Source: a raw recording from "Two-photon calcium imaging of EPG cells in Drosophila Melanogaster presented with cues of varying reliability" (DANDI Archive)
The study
The authors image EPG head-direction (compass) neurons in head-fixed Drosophila walking on an air-supported ball, with a visual stripe and/or wind as direction cues, and ask how cue reliability shapes the head-direction signal and how cues are combined and learned.

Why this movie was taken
It is one of many recordings, an excerpt not chosen for its content. An adult female (60D05/GCaMP7f) has wind as its only direction cue, in closed loop (wind direction moves with the fly's own turns), before a block pairing stripe and wind. EPG axons in the protocerebral bridge run across the frame; each half maps the full circle of directions. GCaMP7f brightens with calcium, a proxy for activity. Top: fluorescence, mean of 12 planes. Bottom: rise above each pixel's 20th percentile in this clip, more smoothed; leftover brain movement also shows, and steady signal is subtracted. 183 frames, 0 to 59.49 s, about 0.33 s apart, each averaging 3 volumes; rigid motion correction; fixed contrast; scale not recorded; view rotated, possibly mirrored. Ball heading, sampled every 1.5 s: 19° at 1.5 s, back to 0° at 3 s, 0 to 5° until 52.5 s, then -3, -1, 7 and -6° from 54 to 58.5 s.

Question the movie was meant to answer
Where along the bridge is EPG activity, and do its position and strength change over time and with the fly's turning when wind is the only cue?

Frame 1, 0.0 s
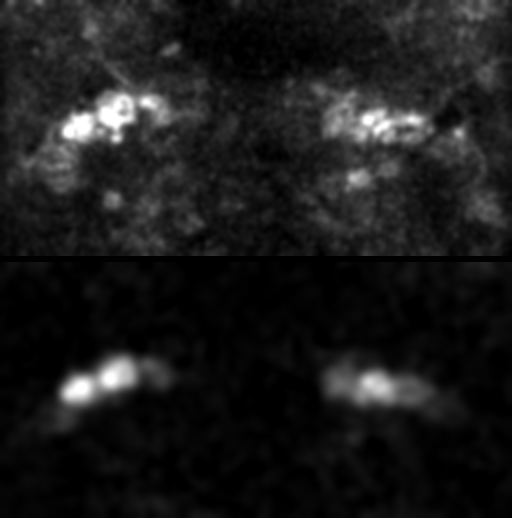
EPG neurons are the fly's compass cells. Each has dendrites in one wedge of the ring-shaped ellipsoid body and sends an axon to a single glomerulus of the protocerebral bridge, so each half of the bridge carries a full copy of the ring. From other work, local excitatory loops and broad inhibition, partly through Δ7 neurons in the bridge, sustain one bump of activity. PEN neurons shift it when the fly turns, and ring neurons anchor it to cues, including wind. With wind alone in closed loop, this recording asks whether that bump stays compact and tracks heading.

At the start the compass is active, with one bump in each bridge half. In one half, two adjacent glomeruli have strong GCaMP7f signal with weak flanks; in the other, one glomerulus leads between dimmer neighbours. The glomeruli toward the midline are nearly silent, as expected if inhibition confines activity to one heading. Because these sites also stand out above their own baseline, they are probably more active now than during much of the clip. The stronger signal in one half may reflect expression or imaging depth rather than a directional difference. One frame cannot link bump position to wind direction.

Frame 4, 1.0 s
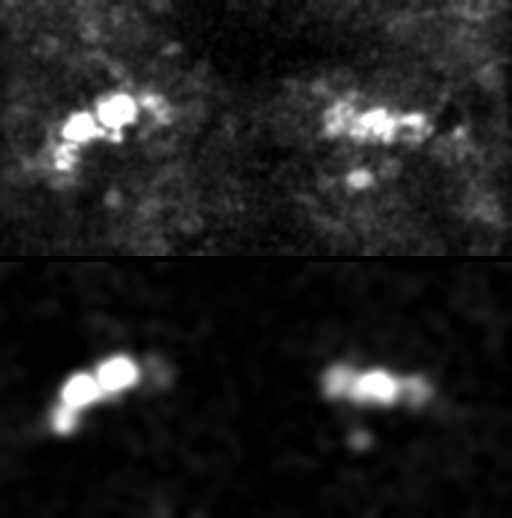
The EPG bump strengthens in both bridge halves, and its edges begin to shift as they would if the compass were rotating slightly. By 0.3 s GCaMP7f signal has already risen in the two leading glomeruli of the stronger half. A third glomerulus on their lateral side is then recruited between 0.7 and 1.0 s, while the medial flank fades. In the other half, the leading glomerulus also intensifies and its flank nearest the midline gains. Both copies thus lean the same way along the bridge, as expected of matched maps of one ring and harder to explain by a general rise in calcium.

The ball heading reads 19° at 1.5 s, so PEN input during a small turn could be pushing the bump, with wind feedback also possible. The shift is less than one glomerulus, and display saturation hides the exact peak. The rise in strength may reflect walking or turning drive. A round spot beside the weaker half also brightens, possibly an EPG cell body.

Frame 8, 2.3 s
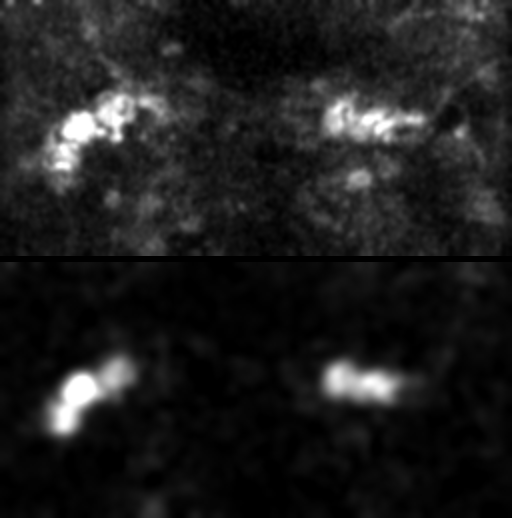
The compass keeps rotating the same way, and the bump moves by handing activity from one EPG glomerulus to the next rather than sliding as a rigid block. In the stronger half, the glomerulus nearer the midline loses GCaMP7f signal steadily from 1.3 to 2.3 s, its lateral neighbour stays saturated, and the newly recruited lateral flank brightens. In the other half, the flank nearest the midline rises to match the former leader while the lateral flank fades. Excitation probably builds on the leading edge as inhibition suppresses the trailing one, although calcium decay makes the trailing loss look slower than the firing change.

The shift is now roughly half a glomerulus or more, perhaps 20 to 40° at about 45° per glomerulus, comparable to the 19° ball reading. Heading returns to 0° by 3 s, yet the bump has not reversed; sparse heading samples leave open lag or drift. The round spot dims along with the lateral flank, fitting a cell body of an EPG neuron losing drive.

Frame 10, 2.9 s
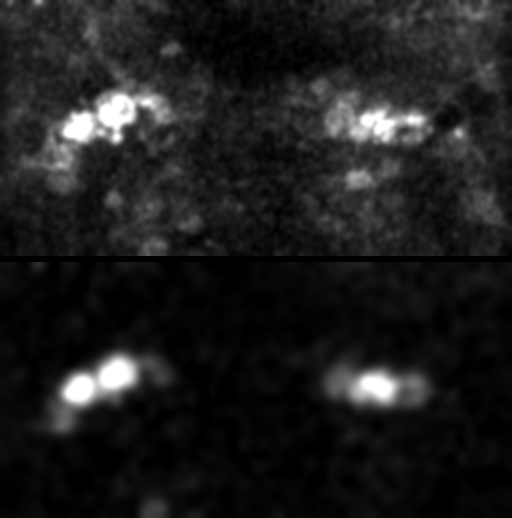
The compass now rotates back, and faster than it went out: both copies of the EPG bump reverse direction within 0.6 s. In the stronger half, the lateral glomerulus recruited earlier loses most of its GCaMP7f signal. The glomerulus nearer the midline climbs back to saturation, and a faint flank appears beyond it. In the other half, the flank nearest the midline fades, the former leader strengthens and the lateral flank returns. These opposite changes in neighbours point to a bump that moves while staying strong, not to a general change in calcium.

Ball heading falls from 19° to 0° by 3 s, so the return fits a counter-turn, probably driven by the opposite PEN population, with wind feedback possibly contributing. The earlier remark that the bump had not reversed by 2.3 s was therefore premature as a hint of drift. The trailing glomeruli fade quickly enough to suggest their firing dropped sharply, probably through inhibition and loss of excitation.

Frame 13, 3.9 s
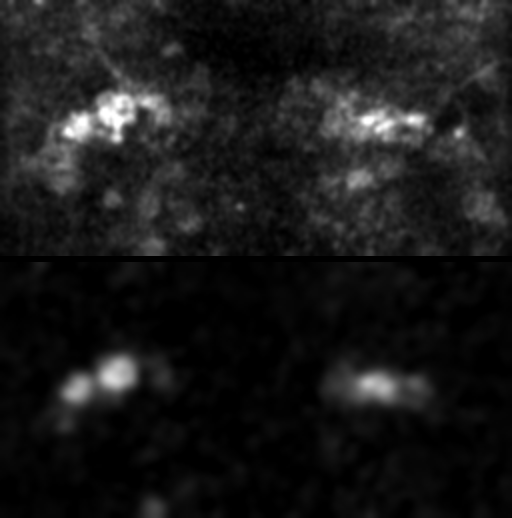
The EPG bump now loses strength while almost holding its position, so the compass has largely stopped rotating and its activity is subsiding. GCaMP7f signal falls in both bridge halves together, most clearly between 3.3 and 3.9 s, and the leading glomeruli drop out of saturation, which may have hidden an earlier decline. The signal falls in place, unlike the opposite changes between neighbours seen during the turns. In the stronger half, the glomerulus nearer the midline outlasts its lateral partner, and in the other half the medial flank fades while the leader persists, hinting at a small final shift in the return direction.

Ball heading is back at 0° by 3 s and then stays within 5°, so the fly has probably stopped turning and PEN drive has dropped. In other recordings, EPG activity often weakens when flies stand still; walking speed is not given here. Largely unchanged surrounding tissue argues against a general loss of focus. The bump remains compact, so heading is still represented, only more weakly.

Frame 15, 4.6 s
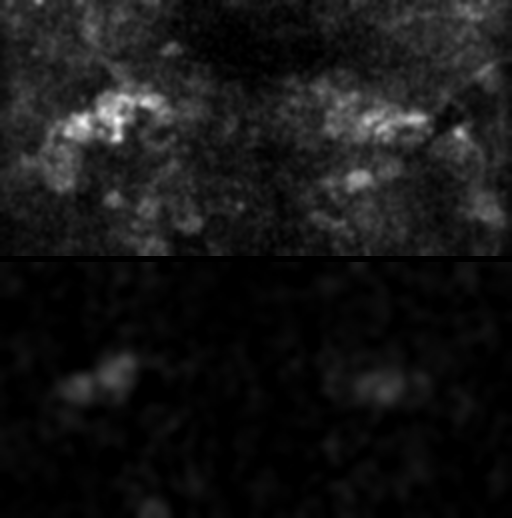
The compass keeps quieting without rotating: EPG activity drains from the same glomeruli in both bridge halves at once. The two leading glomeruli of the stronger half and the single leader of the other lose about a third of their GCaMP7f rise by 4.2 s and more than half by 4.6 s, while their faint flanks nearly vanish. No neighbour brightens as they fade, so the small final shift suggested at 3.9 s did not develop.

The signal halves in roughly half a second, in step across the bridge. Indicator decay smooths this, so firing may have dropped somewhat earlier, but an input to the whole ring was probably withdrawn. With heading steady within 5°, loss of walking or turning drive is a likely cause: in other flies EPG bump intensity in the bridge grows with turning speed while its width does not (PMC5440168). Walking speed is unknown here. Cell bodies below the bridge stay about as bright, which argues against a large focus change.

A weak residue at the same glomeruli suggests the heading estimate persists at low gain. Because the baseline is subtracted, sustained firing there could be larger than it appears.

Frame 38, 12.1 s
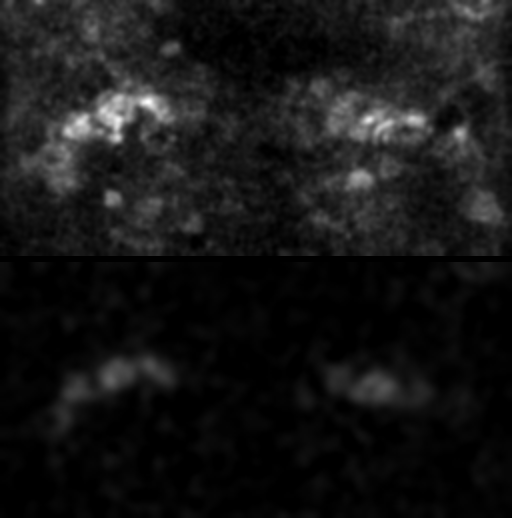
The compass falls to its resting floor, stirs weakly, then switches back on as a wider patch. The EPG residue recovers slightly at 4.9 to 5.2 s, is down to faint traces by 5.9 s and gone by 6.9 s, so it was the tail of the decline rather than the stable low-gain heading estimate suggested at 4.6 s. Brief, weak signals return in both bridge halves at about 7.5 to 8.2 s and 8.8 s, barely above noise, and again at 11.4 s; between them the bridge is at baseline, although weak steady firing would be subtracted.

By 12.1 s GCaMP7f signal has returned more clearly. The former leaders are active again, and neighbours join on both flanks, including one nearer the midline in each half. A rotation would shift both copies the same way along the bridge, so this is broadening rather than a turn, consistent with heading held at 1 to 3°. The patch is weak and this width rests on one frame, so it may partly be noise. A ball that does not turn makes renewed turning an unlikely trigger; arousal, a leg or body movement without turning, or spontaneous fluctuation of the ring could revive it.

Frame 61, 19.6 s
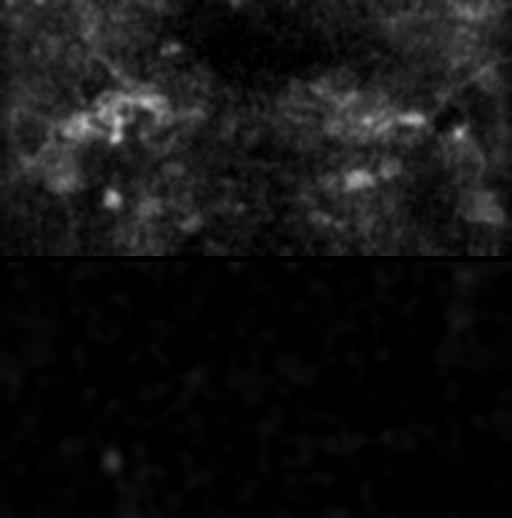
The compass now flickers on and off in place: EPG activity returns in brief episodes at nearly the same glomeruli. The broad patch at 12.1 s becomes a stronger and more peaked bump at 12.7 to 13.1 s, because the leaders gain GCaMP7f signal while the flanks do not keep pace, which fits local excitation working against broad inhibition. Both bridge halves then fade to baseline by 14.4 s, relight weakly at 15.4 to 16.0 s, are dark at 16.7 s, return by 18.3 s, weaken through 19.3 s and are dark again at 19.6 s.

Because both halves switch together, a shared drive probably gates the ring. Heading stays at 3 to 4°, so turning is not that drive; arousal, small movements that do not turn the ball, or a network fluctuation remain possible. Similar positions on each return suggest that wind input or a subthreshold trace restores the same estimate. At 18.3 s one half leans laterally and the other medially, the same way along the bridge, but the signal is weak and the lean lasts only one or two frames.

A cell body below one half brightens gradually whether the bump is on or off, so it does not report the bump; slow focus drift may contribute.

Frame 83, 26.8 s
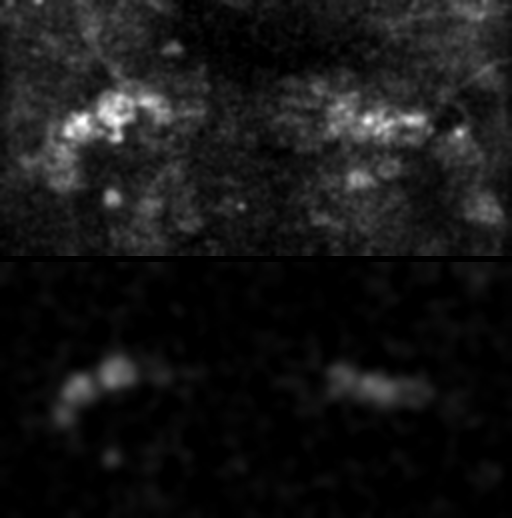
The compass stays gated on and off, and each time the ring re-ignites, the EPG bump returns in nearly the same glomeruli. Both bridge halves stay near baseline through 22.2 s apart from a faint paired blink at 20.6 s. They relight from 22.6 s to a peak at 23.5 s, are almost silent again from 24.5 to 25.8 s, and reach a somewhat stronger peak at 26.8 s. This paired switching again points to a shared drive, acting while heading stays within 5°.

At 23.2 s the stronger half leans laterally and the other medially, as at 18.3 s. Yet by 23.5 s, in the same episode, the more medial leader and the other half's central glomerulus have gained and the bump is nearly centred. At 26.8 s it is again near its usual centre, with modest flanks.

The lean is therefore a momentary jitter in a weak signal, not a stored offset or a turn. The stable position could come from wind input, subtracted weak firing or a fixed bias in the ring; without turns, these cannot be separated.

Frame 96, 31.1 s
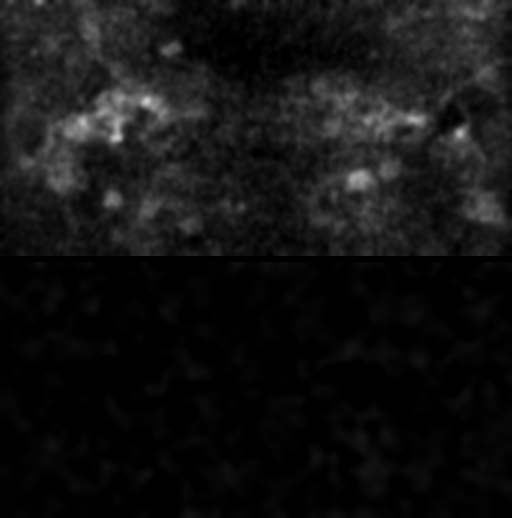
The compass goes through two complete on-off cycles, with the EPG bump re-forming at the same place rather than travelling. GCaMP7f signal falls to near baseline in both bridge halves by 27.5 s and is strong from 28.1 to 28.8 s. It collapses almost completely by 29.1 s and stays off at 29.4 s. It relights at 29.7 to 30.1 s, then fades by 30.4 s and is gone by 31.1 s.

The two episodes differ slightly. In the first, the lateral leader of the stronger half dominates until its medial neighbour catches up at 28.8 s. In the second, the medial leader is level or slightly ahead and flanks join on both sides. The other half keeps its centre throughout, so the copies do not shift together as in a turn, consistent with heading steady at about 4°.

Between 28.8 and 29.1 s about three quarters of the rise disappears in 0.3 s, so EPG firing probably stopped abruptly and in both halves at once, as if a shared drive were withdrawn. Fibres and cell bodies outside the bridge do not dim and brighten with the bump, which argues against brain movement as the cause of the cycling.

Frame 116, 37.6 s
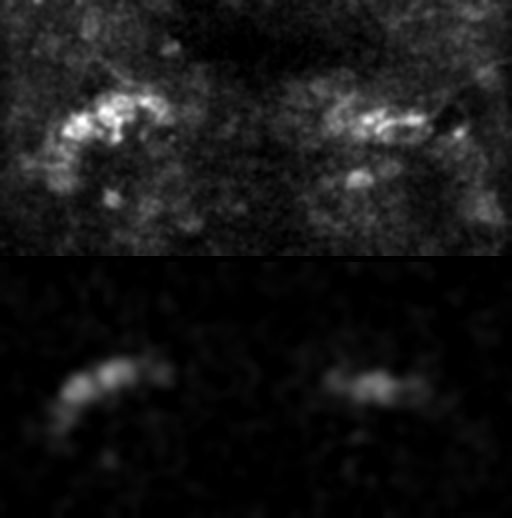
The compass blinks weakly several times and then relights more strongly, so the drive that switches it on appears graded rather than all-or-none. EPG activity is at baseline in both bridge halves through 31.7 s. It rises weakly at 32.4 s, 34.0 s, 35.0 s and 36.3 s, with dimmer or dark gaps between; at 35.3 s nearly all of the rise seen 0.3 s earlier is gone. From 37.3 to 37.6 s the usual two glomeruli of the stronger half and the central one of the other become clearly bright, with flanks active on both sides of each.

The bump keeps nearly the same centre in the weak and strong episodes. One half leans laterally and the other medially at 33.3 s, but by 34.0 s the medial side has gained in the stronger half, so the lean does not last. Flanks scale roughly with the leaders, so the wider look of the strong episode mostly reflects higher gain on the same pattern.

Heading is constant at 4°, so this is not turning. Arousal, movement that leaves the ball's heading unchanged, or spontaneous fluctuation could supply the drive. Cell bodies hardly change while the bump glomeruli do, which supports a real rise in activity.

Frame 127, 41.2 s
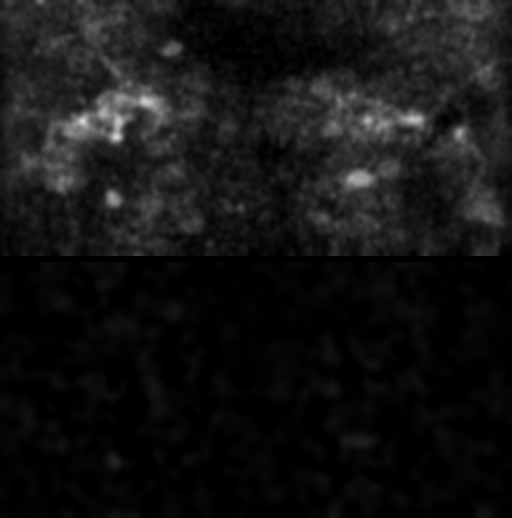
The compass goes through three bright phases with no rotation, each followed by a sharp loss of EPG activity in both bridge halves. GCaMP7f signal drops to less than half by 38.2 s and recovers at 38.6 to 38.9 s. It nearly vanishes at 39.6 s, climbs from 39.9 s to a moderate peak at 40.5 s, well below the level at the start of the clip, and is at baseline by 41.2 s. The same glomeruli return each time. At 39.9 s the more medial leader returns before its lateral partner in the stronger half without a clear matching shift in the other, and heading stays at 4°.

The rises and falls are too well matched between the halves to be noise. The last fall takes about 0.7 s, quicker than the dimming after 3 s, so firing probably stops outright between episodes and indicator decay shapes the tail.

The bump glomeruli shine up to twice their resting brightness at 40.5 s, while cell bodies and fibres outside the bridge differ little from 41.2 s. The dim bridge keeps its sharp outline. A focus shift large enough to hide the bump should have changed those structures too, so repeated bursts of shared drive are the better explanation, and the graded-drive reading stands.

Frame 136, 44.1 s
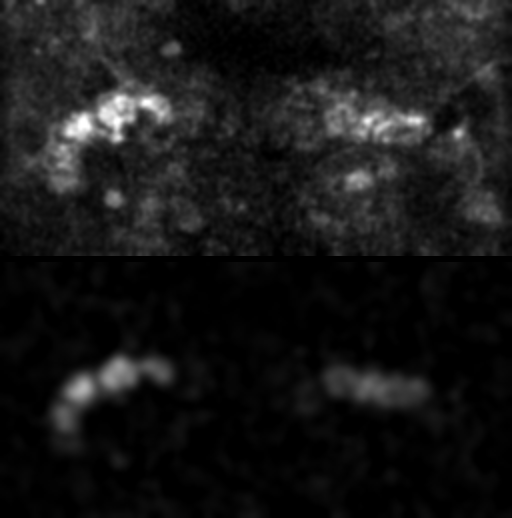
The compass stays silent in both bridge halves through 42.5 s, then re-ignites at its usual place and widens as it strengthens. At 42.8 s the two leaders of the stronger half return weakly. By 43.1 s they are joined by a lateral flank, while the other half favours its central and medial glomeruli, the same slight lean seen briefly in some earlier weak episodes. After a small dip at 43.8 s, GCaMP7f signal surges by 44.1 s. A medial flank joins in the stronger half and the lateral side fills in the other, so the EPG patch becomes broader and more centred, covering about four glomeruli in the stronger half.

With heading constant at 4°, this is probably recruitment around one stored direction, not a turn. Because the widening follows a narrower start, it does not fit my suggestion at 12.1 to 13.4 s that a patch begins broad and is then sharpened; the order seems to vary between episodes. Matched edges in the two halves, and tissue outside the bridge that does not brighten with them, fit real ring activity.

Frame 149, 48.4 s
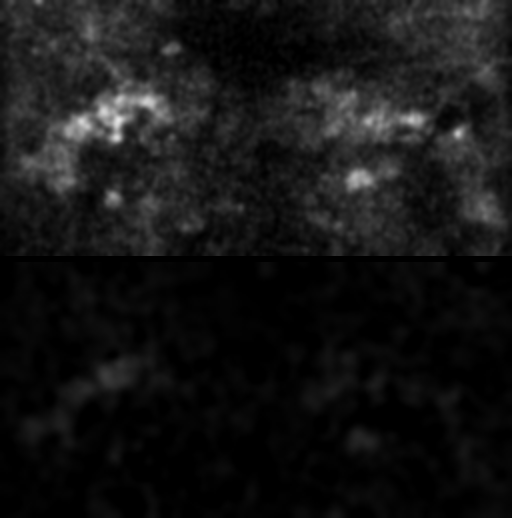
The EPG bump pulses at one place while its strength declines, and it does not rotate. In both bridge halves GCaMP7f signal halves within 0.3 s of its peak, at 44.5 s, and is back at 44.8 s. Further pulses follow at about 46.1 and 46.7 to 47.1 s, with a trough between them at 46.4 s. The pulses then weaken, leaving only a trace at 48.4 s. The lead switches between neighbouring glomeruli of the stronger half from pulse to pulse without a sustained shift, and heading stays at 4°.

The paired pulses suggest that the drive to the ring comes in bursts a fraction of a second to a second or so apart, each re-exciting a bump that has not fully decayed, so the ring never quite goes dark until the end. Slow waning of this drive then leaves EPG neurons too weakly excited to hold the bump.

The medial flank of the stronger half comes and goes with the pulses, present at 45.8 and 46.1 s and weak at 45.1 and 45.4 s, so it mostly scales with the rest of the bump. The cell body below the weaker half varies independently of these pulses. Nothing outside the bridge brightens and dims with the bump, so focus shifts are an unlikely cause.

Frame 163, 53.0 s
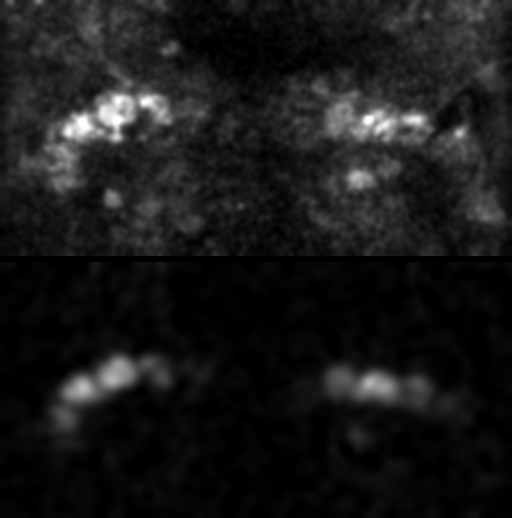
The compass flares once more, goes dark, blinks weakly and then re-ignites at the same place. Both bridge halves brighten together at 48.7 s and fall back to a faint trace by 49.0 s. EPG signal is at baseline from 49.4 to 50.7 s, the longest fully dark spell since 42 s. It rises weakly in both halves at 51.6 s, after a fainter hint from 51.0 s, and is off again at 52.3 s. It relights at 52.6 s, and by 53.0 s the two usual leaders and the other half's central glomerulus are bright, with weaker flanks on both sides of each. This is already stronger than any episode since the early decline.

Both halves re-form around their old centres, so this is not a rotation, and heading up to 52.5 s stays within 5°. Returning drive, perhaps from movement or arousal, probably revives a position held by wind input, subtracted weak firing or ring bias.

A rise within 0.7 s is compatible with GCaMP7f. Only the bridge glomeruli gain strongly, while the cell body below the weaker half changes little, so a real rise in EPG activity is the best reading.

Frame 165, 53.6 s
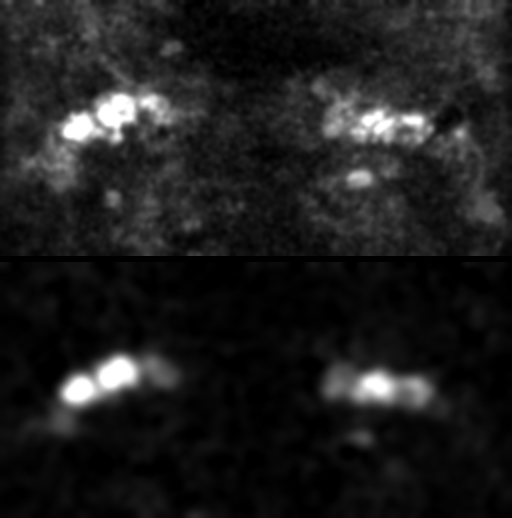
The compass gains strength in place, and the re-ignited EPG bump becomes more peaked instead of spreading. In the stronger half, GCaMP7f signal rises first in the more medial leader by 53.3 s, and its lateral partner catches up to saturation by 53.6 s. The other half's central glomerulus and lateral neighbour also brighten, while the other flanks stay weak or nearly flat. The late gain is toward the lateral end in both halves, which is opposite to the matched lean expected of rotation. Heading goes from 5° at 52.5 s to -3° at 54 s, the first sampled change of more than 1 to 2° since 3 s, though far less than one glomerulus of turning.

The bump thus regains the strength of its first seconds just as the ball turns again. This agrees with other flies, in which EPG bump intensity rises with turning speed (PMC5440168), so movement-related drive to the ring is a likely cause. Local excitation probably amplifies the leaders while broad inhibition holds the flanks down. The cell body below the weaker half brightens along with the bump, as it did during the first turn, as expected if it belongs to an active EPG neuron.

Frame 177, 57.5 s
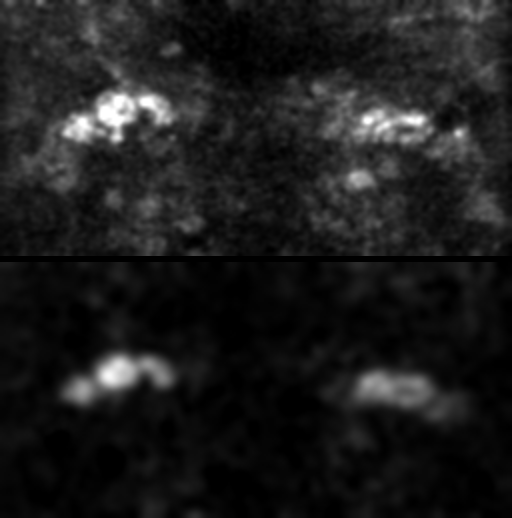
The EPG bump stays lit for about four seconds and shifts with the fly's small turns, leaning in the direction of the return turn near 2.9 s. GCaMP7f signal dips in both bridge halves at 54.3 s, rebounds at 54.9 s, stays high through 56.2 s and then falls.

The lean begins at full strength. From 53.6 to 54.6 s the lateral flank of the stronger half disappears. By 54.9 to 55.2 s its medial flank is strongly active, while in the other half the lateral neighbour and the glomerulus beyond it brighten. Both copies have then moved the same way by about a third of a glomerulus, roughly 13°, although display saturation makes this approximate. The shift partly relaxes by 56.9 s, as the medial flank of the stronger half fades and the other half's medial side recovers. It returns by 57.5 s: the lateral leader of the stronger half has lost about half its rise while the medial flank regains signal, and in the other half the medial flank shrinks and the lateral neighbour nearly matches the central glomerulus.

Ball heading goes from 5° at 52.5 s to -3° at 54 s, to 7° at 57 s and -6° at 58.5 s. The lean, its relaxation and its return have the signs expected from these turns and from the first turn of the clip, so PEN input probably moved the bump. The agreement is suggestive, because heading is sampled only every 1.5 s.

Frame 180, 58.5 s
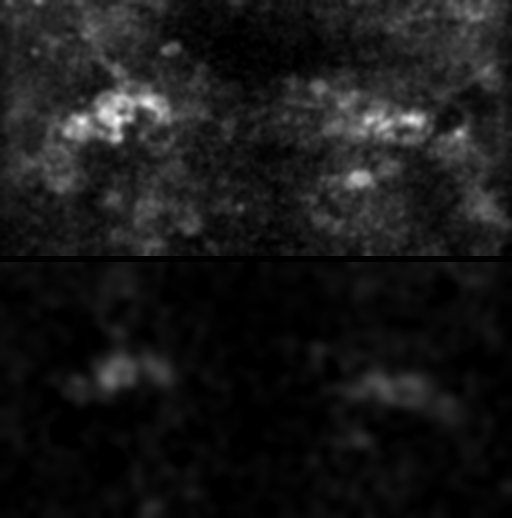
The compass subsides again, and the EPG bump shifts a little further in the same direction before holding that offset as it fades. In the stronger half, the lateral leader loses proportionally most GCaMP7f signal by 57.9 s, while the medial flank holds up better and outlasts it. In the other half, the lateral neighbour draws closer to the central glomerulus as both dim. Strength levels off or recovers slightly at 58.2 s, and both halves drop together by 58.5 s, leaving a weak signal at the same glomeruli.

From 56.9 to 58.2 s the two copies move about 0.4 glomerulus on average, or roughly 17°, close to the 13° that the ball turns between the 57 and 58.5 s samples. A link to PEN input is therefore reasonable, although heading is sparsely sampled and uneven decay between neighbours could add to the apparent shift. The shared fall probably reflects waning drive to the ring, since both halves lose signal together while surrounding cell bodies change little.

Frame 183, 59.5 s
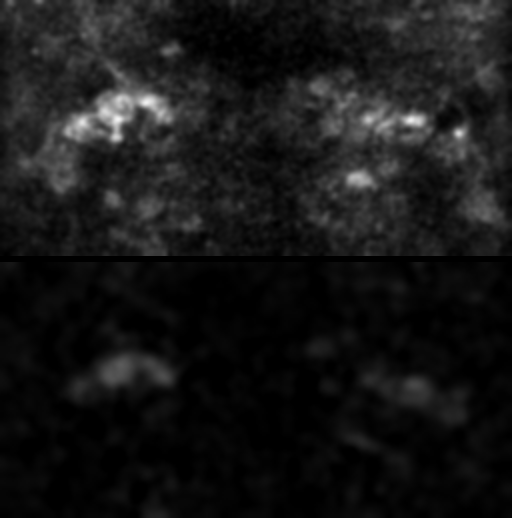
The compass does not shut off at 58.5 s: the EPG bump flares once more in both bridge halves at 58.8 s, drops by 59.2 s and stays weakly lit to the end. The paired flare fits a brief pulse of shared drive, perhaps movement or arousal, like the earlier flickers.

The lean seen since 57.5 s persists and may grow slightly. In the stronger half, the medial flank reaches about three quarters of the medial leader by 59.5 s, while the lateral leader stays weak. In the other half, the lateral neighbour now clearly outshines the central glomerulus. This matched offset supports a small bump shift with the late turn to -6°, though the signal is weak and no later heading sample tests it.

Overall, bump strength varied far more than position, and it was greatest in the two periods when the ball turned. With so little turning, the clip cannot show whether wind anchored it.

